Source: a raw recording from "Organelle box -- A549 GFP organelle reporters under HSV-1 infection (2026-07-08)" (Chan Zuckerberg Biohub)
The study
Live human A549 lung adenocarcinoma cells, each well carrying one GFP-tagged organelle marker, are filmed uninfected or infected with mCherry-tagged herpes simplex virus 1 (HSV-1) at MOI 3, on a spinning-disk confocal.

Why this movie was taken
It is one of 18 uninfected control fields (wells A3, D3) for this marker, alongside 32 infected fields (wells B3, C3). Nobody chose it for what it shows, and it may be uneventful. Top left: GFP-TOMM70, mitochondrial outer membrane, a maximum projection that may not span the full cell depth. Top right: label-free phase, reconstructed from brightfield, one plane. Bottom left: the virus's mCherry channel, one plane; no virus was added to this well. Bottom right: Hoechst (DNA), one plane. There are 7 frames, 3 h apart, from 0 to 18 h after virus was added to the infected wells; cells can move, divide or detach unseen between frames. Scale 0.351 µm per pixel. Contrast is fixed, fluorescence is shown with gamma 0.7, and the brightest parts can saturate. Bleaching, drift and focus are uncorrected. Fields of one well may overlap.

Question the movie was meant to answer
Without virus, what happens to the mitochondria, nuclei and cell layer over 18 h, as a baseline for the infected wells?

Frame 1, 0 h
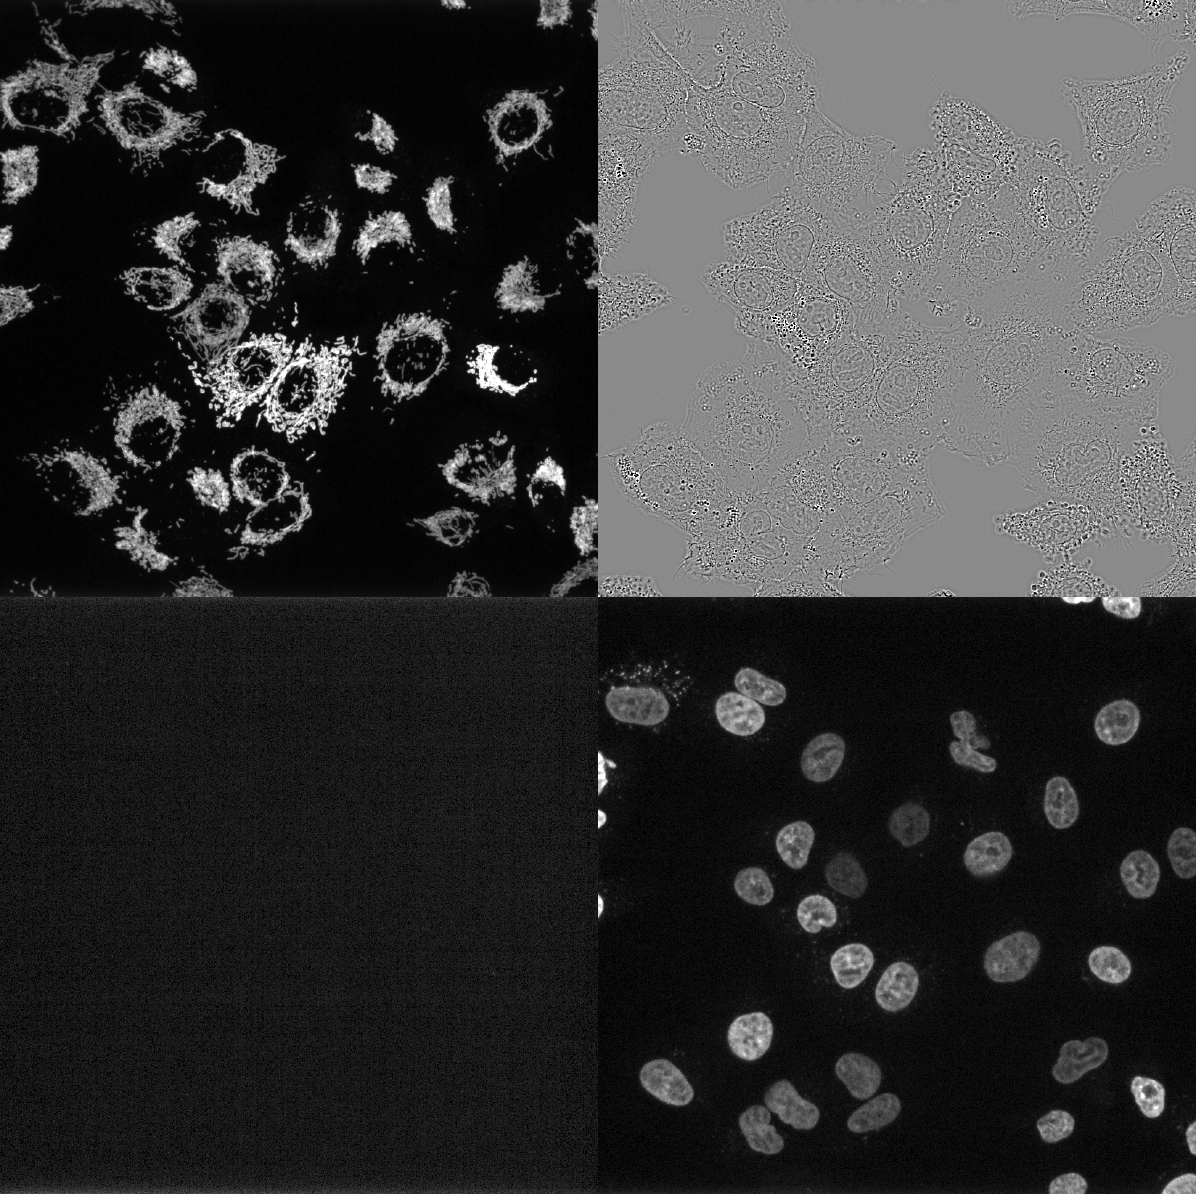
These A549 cells, an epithelial line from a lung adenocarcinoma, carry GFP on TOMM70, an outer-membrane receptor that hands cytosolic precursor proteins to the mitochondrial import machinery. The tag therefore outlines the mitochondria but does not report their membrane potential or ATP output. In healthy cells, fusion and fission continually remodel these organelles, while microtubule motors distribute them. HSV-1 is known from other work to reorganise mitochondria (PMC8609356) and the nucleus (PMC13757682), so this virus-free well asks how much both change through ordinary growth, migration and division.

At 0 h the cells form a spread, subconfluent layer with about a quarter of the substrate open to move into. Their mitochondria are mostly short tubules and threads packed around the nucleus, as a ring in some cells and a one-sided cap in others, with few reaching the thin periphery. Two adjacent cells, possibly sisters, and a separate third at the right have at least 1.6 times the GFP-TOMM70 signal of typical neighbours, probably through higher expression. Their outer mitochondria are beaded or curled into small loops, although display saturation exaggerates the width. Most nuclei are smooth interphase ovals with dark nucleoli; a few are indented or lobed, common in this cancer line. I see no clear mitotic figure. Dark granules crowd some cells, perhaps lipid droplets or other vesicles. The mCherry channel contains only background, as expected without virus.

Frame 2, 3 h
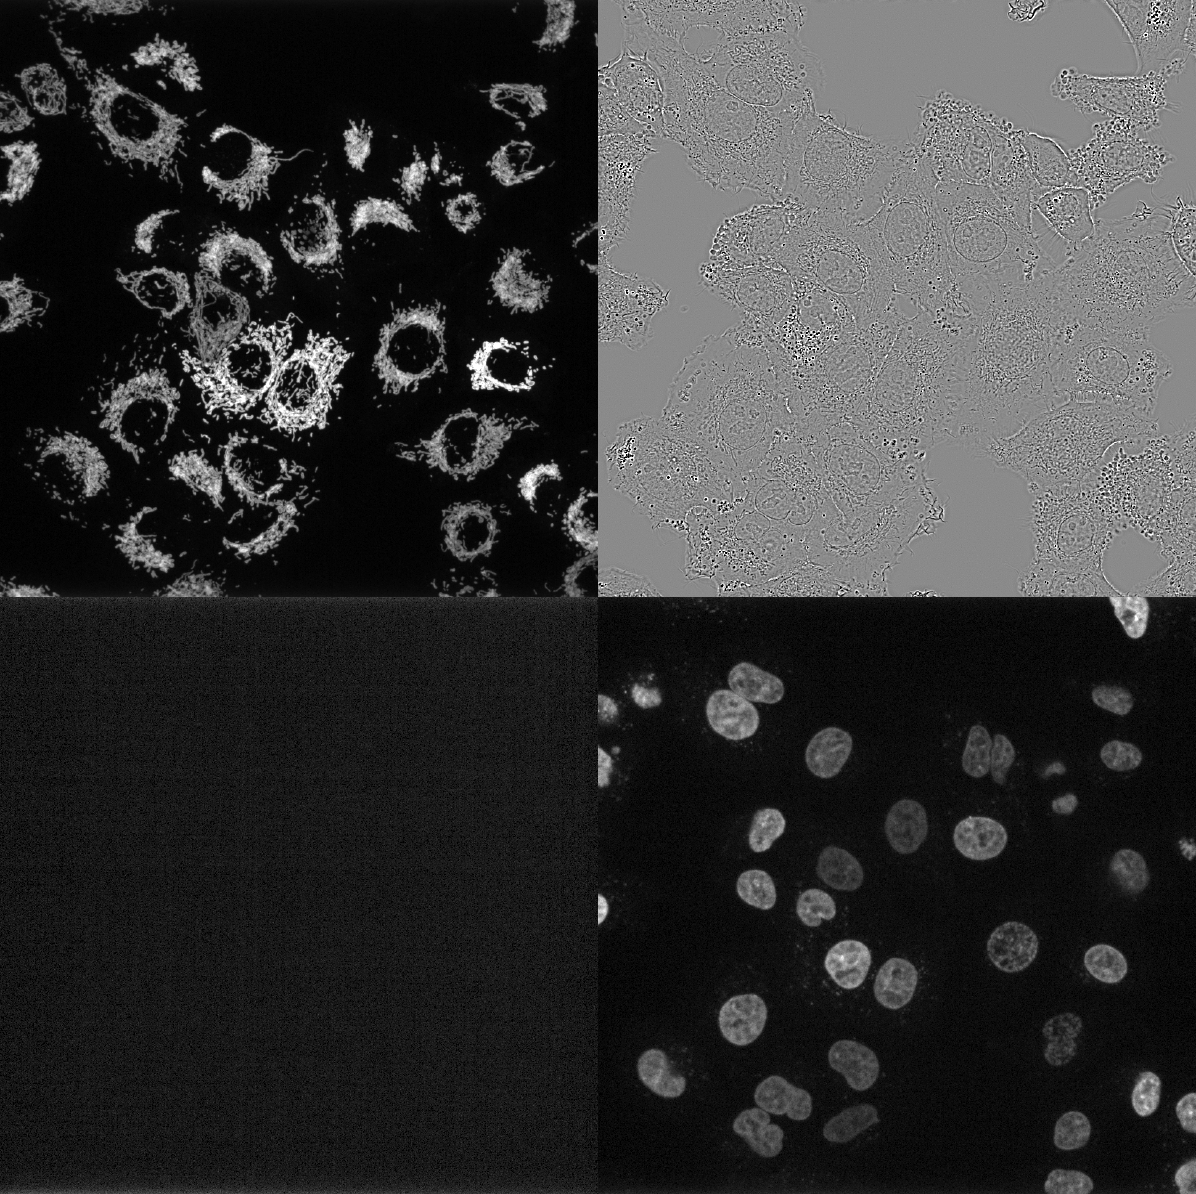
The uninfected layer is proliferating, and one mitosis is caught directly: a cell at the right edge, flat with a smooth oval nucleus at 0 h, has rounded up on retraction fibres with its DNA condensed into a clump of distinct chromosomes, probably prometaphase. Its visible mitochondria have drawn away from the chromosomes. Three other cells appear to have divided within these 3 h. At the upper right, one large cell has given way to two small neighbours, each with a compact nucleus and its own mitochondria. A similar replacement lies just below and inward, where two small cells share a fresh boundary, and a third is likely near the upper-left edge. Those mitoses fell between frames, so the pairing is inferred. Both presumed daughters receive mitochondria because these organelles cannot be made from scratch; their networks are already gathered around the new nuclei.

Elsewhere, the mitochondria remain tubular and perinuclear, although caps and rings have shifted as cells spread and move, most clearly in a right-hand cell that now extends mitochondria at both ends. That cell's nucleus and one large nucleus above it have become finely speckled, perhaps early chromosome condensation, but a different optical plane could mimic this.

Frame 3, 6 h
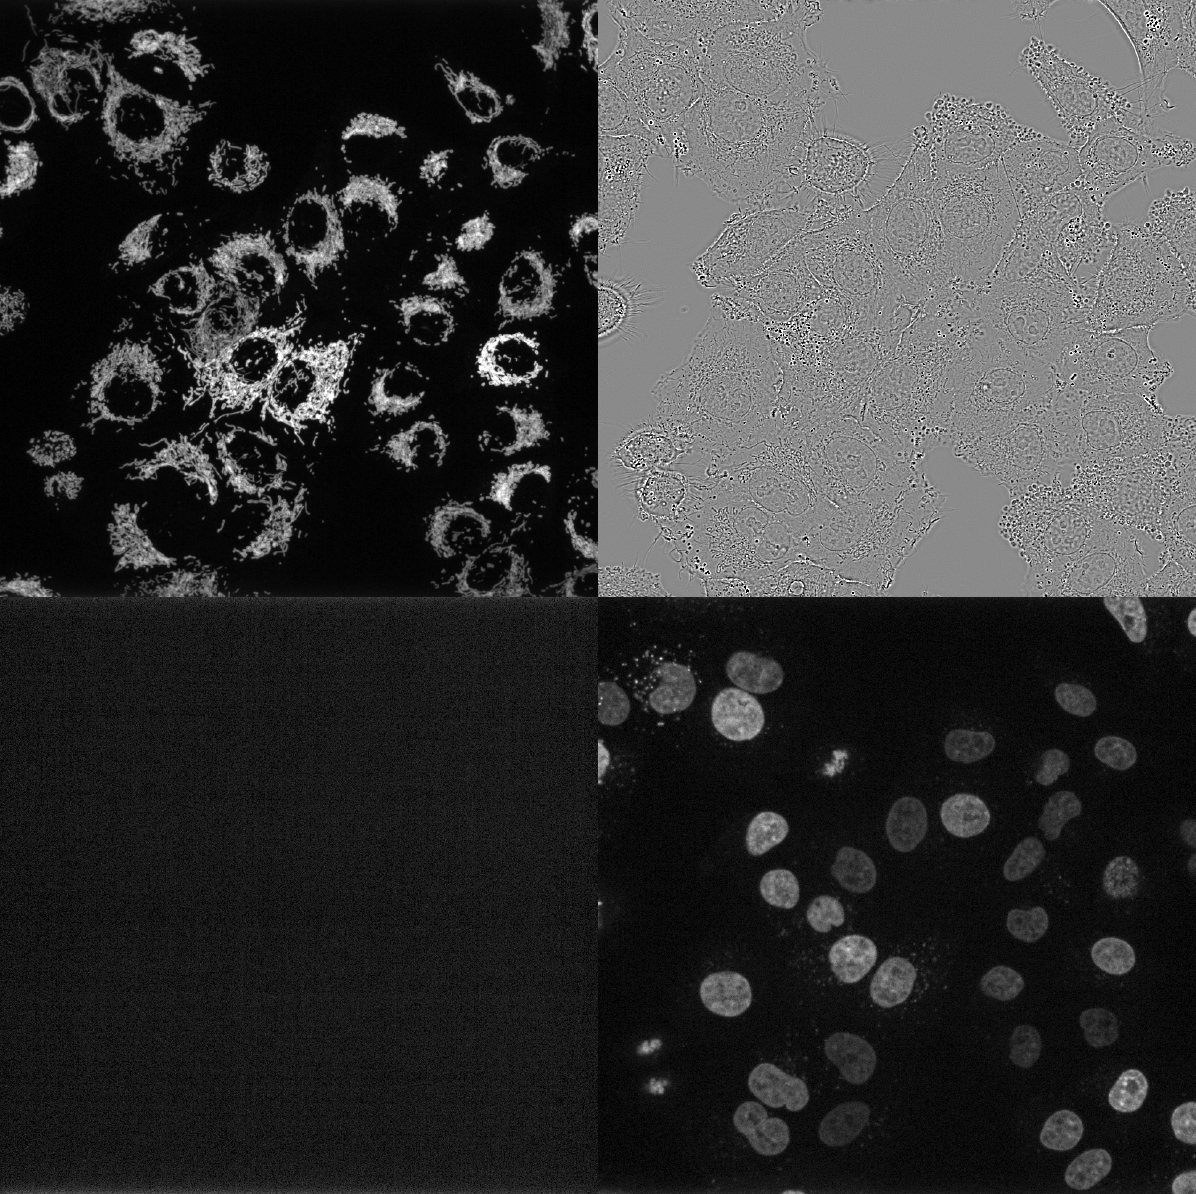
The layer is still proliferating, with two mitoses now in view at different stages. An upper cell has rounded up, leaving retraction fibres anchored to the substrate. Its DNA has condensed into one irregular mass, indicating prometaphase or metaphase, and its mitochondria ring the spindle region as separate short tubules. At the lower left, a cell has reached late anaphase or telophase: two compact chromosome masses lie apart in two rounded halves, each with its own cluster of short mitochondria. Mitotic fission driven by CDK1 and DRP1, known from other cells (PMC8595210), probably helps share them out. A cell at the left edge is also rounded, but its chromosomes are not clear.

The right-edge cell that was condensed at 3 h has been replaced by two decondensed nuclei in a re-flattened area. The large speckled nucleus at 3 h has also been replaced by two smaller ones, supporting early condensation. The nearby cell with mitochondria at both ends, whose nucleus was also speckled, seems to have divided too. The last two pairs have already rebuilt perinuclear caps. Another right-hand nucleus is now speckled, perhaps next to divide.

The bright adjacent pair remains in interphase, with mitochondrial threads extending farther outward.

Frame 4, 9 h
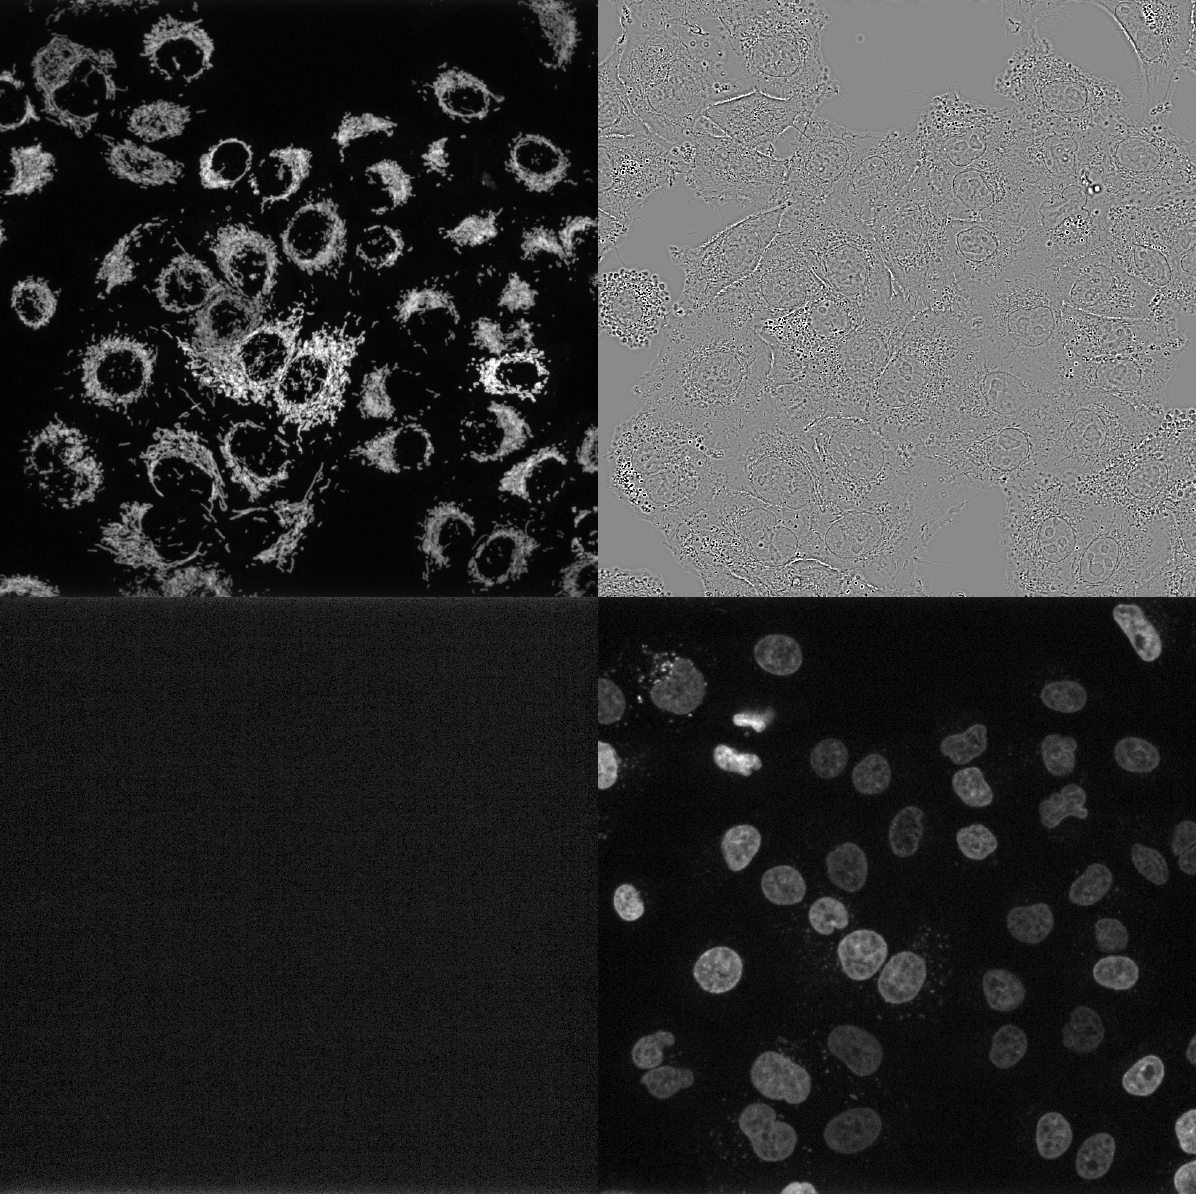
Cells are still cycling, and both mitoses caught at 6 h have finished within 3 h. The rounded upper cell is now two flattened daughters with smooth nuclei, one inside a mitochondrial ring and the other beside a cap. The lower-left telophase has produced two decondensed, lobed nuclei with adjoining mitochondrial clusters; I cannot tell whether a membrane fully separates them.

A new division is ending at the upper left, where one large nucleus has become two compact, parallel chromatin masses. Each already has its own mitochondria and a boundary lies between them, so this is probably telophase with cytokinesis well advanced. Nearer the centre, another large nucleus has been replaced by two small ones, and the speckled right-hand nucleus probably divided too, although neighbours shifted there.

The bright pair stays in interphase, but its peripheral mitochondria look shorter, while some lower cells have longer threads. Without virus, network length thus varies from cell to cell, probably through the local fusion–fission balance.

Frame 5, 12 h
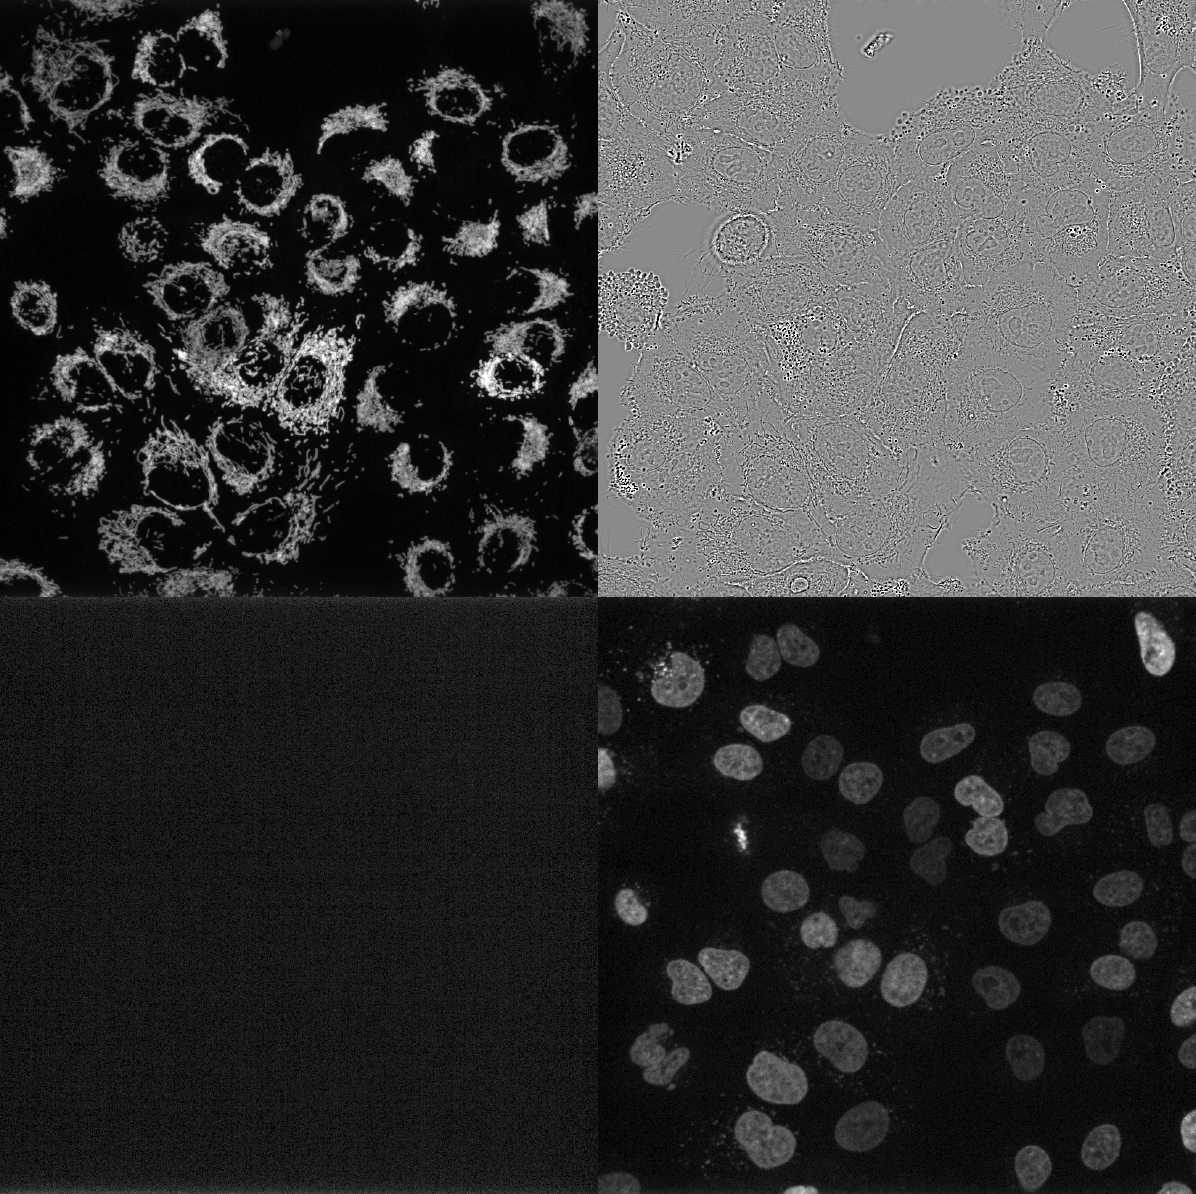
The uninfected layer keeps dividing and is filling its gaps. A left-of-centre cell that was flat at 9 h, with mitochondria capped on one side, has rounded up and aligned its chromosomes in a narrow metaphase plate. Its mitochondria are now short pieces spread around the spindle, so the interphase cap was dismantled within 3 h. They look sparse, with about half the cell's earlier GFP signal, but part of a rounded, taller cell may lie outside the projected depth, so this need not mean mitochondria were lost.

Three other cells probably divided unseen: one at the top, one at the left and one above the bright pair. Each single nucleus is now a closely apposed pair with separate mitochondrial clusters. A new dim nucleus beside the bright pair may mark a fourth. The upper-left telophase pair has decondensed its chromatin and rebuilt perinuclear networks.

The lower-left nuclei remain lobed and lie close together, flanked by mitochondria with no clear separation. Faulty segregation or failed cytokinesis is possible, but not shown.

Cells have narrowed the lower-right gap, probably through spreading, migration and added daughters. The bright pair stays in interphase, with tubular mitochondria.

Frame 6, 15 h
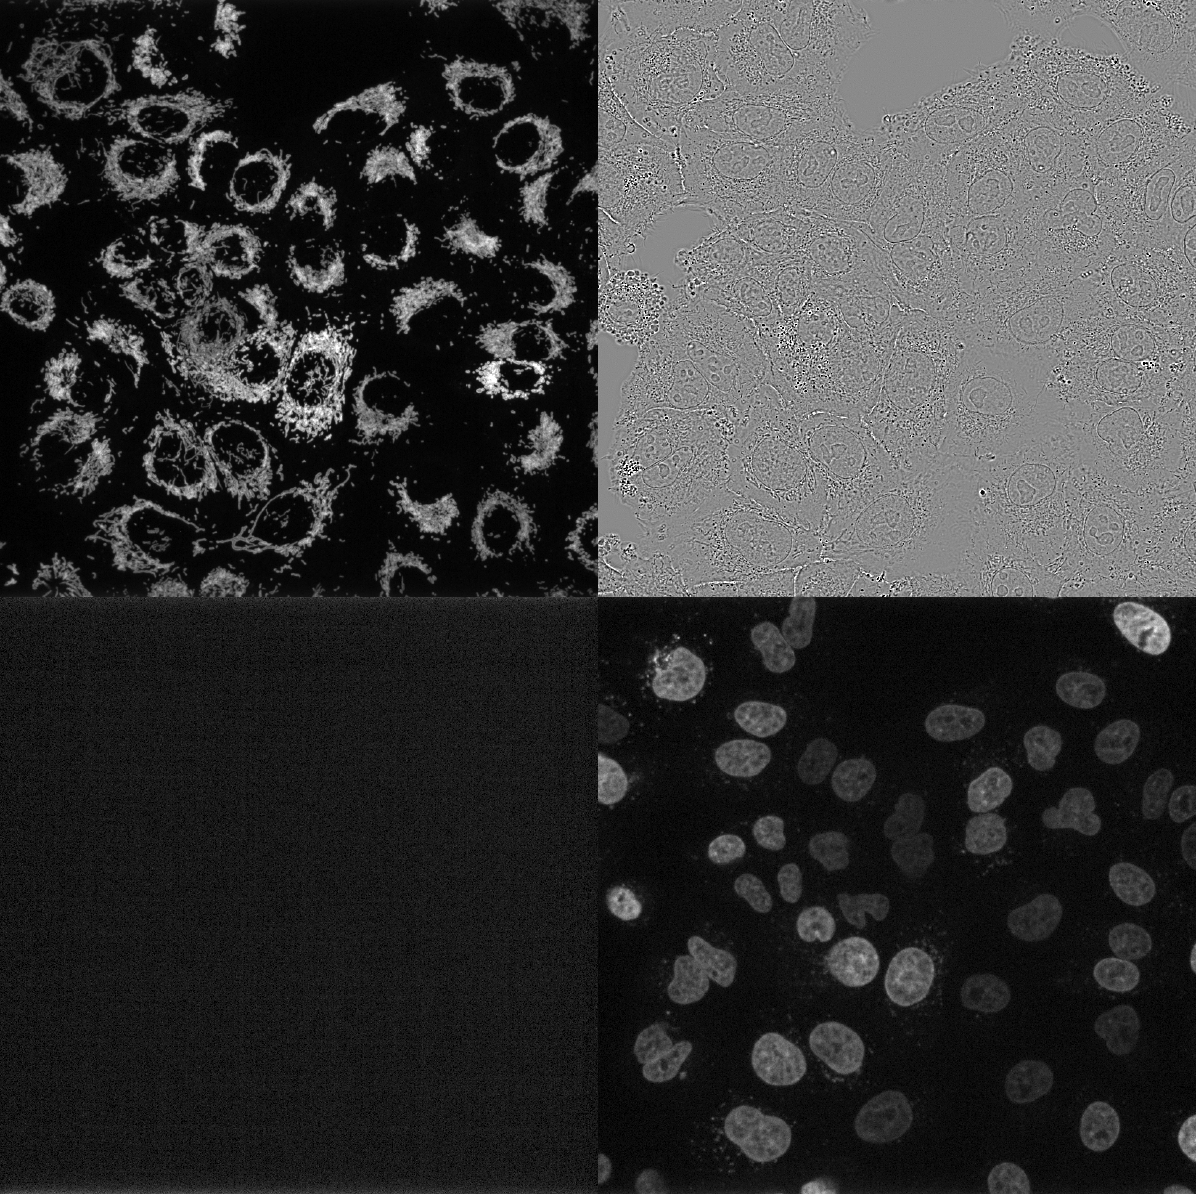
The uninfected cells are still completing the cycle. The 12 h metaphase cell has flattened again, leaving two small nuclei on either side of where its plate stood, as that plate's orientation predicts. Just below, another small pair has replaced a single large interphase nucleus, so that cell probably went through mitosis unseen. All four presumed daughters already have partial mitochondrial rings or caps, showing how fast perinuclear networks are rebuilt. The first pair together carries about twice the GFP captured at metaphase, close to the pre-mitotic level, so the sparse look then was probably a depth effect. Re-spreading of the rounded cell probably helps close the left-hand gap. I see no clear mitotic figure now.

The two lower cells extend long, branched mitochondria toward each other, while the TOMM70-bright cells have shorter, more beaded or ring-like ones. These cells already showed beads and small loops at 0 h, so accumulating imaging stress is an unlikely cause; high TOMM70, fission or mild swelling remain possible but untested.

The lower-left nuclei remain closely apposed, and the dim nucleus beside the bright pair is now strongly lobed, so irregular nuclei also arise without virus.

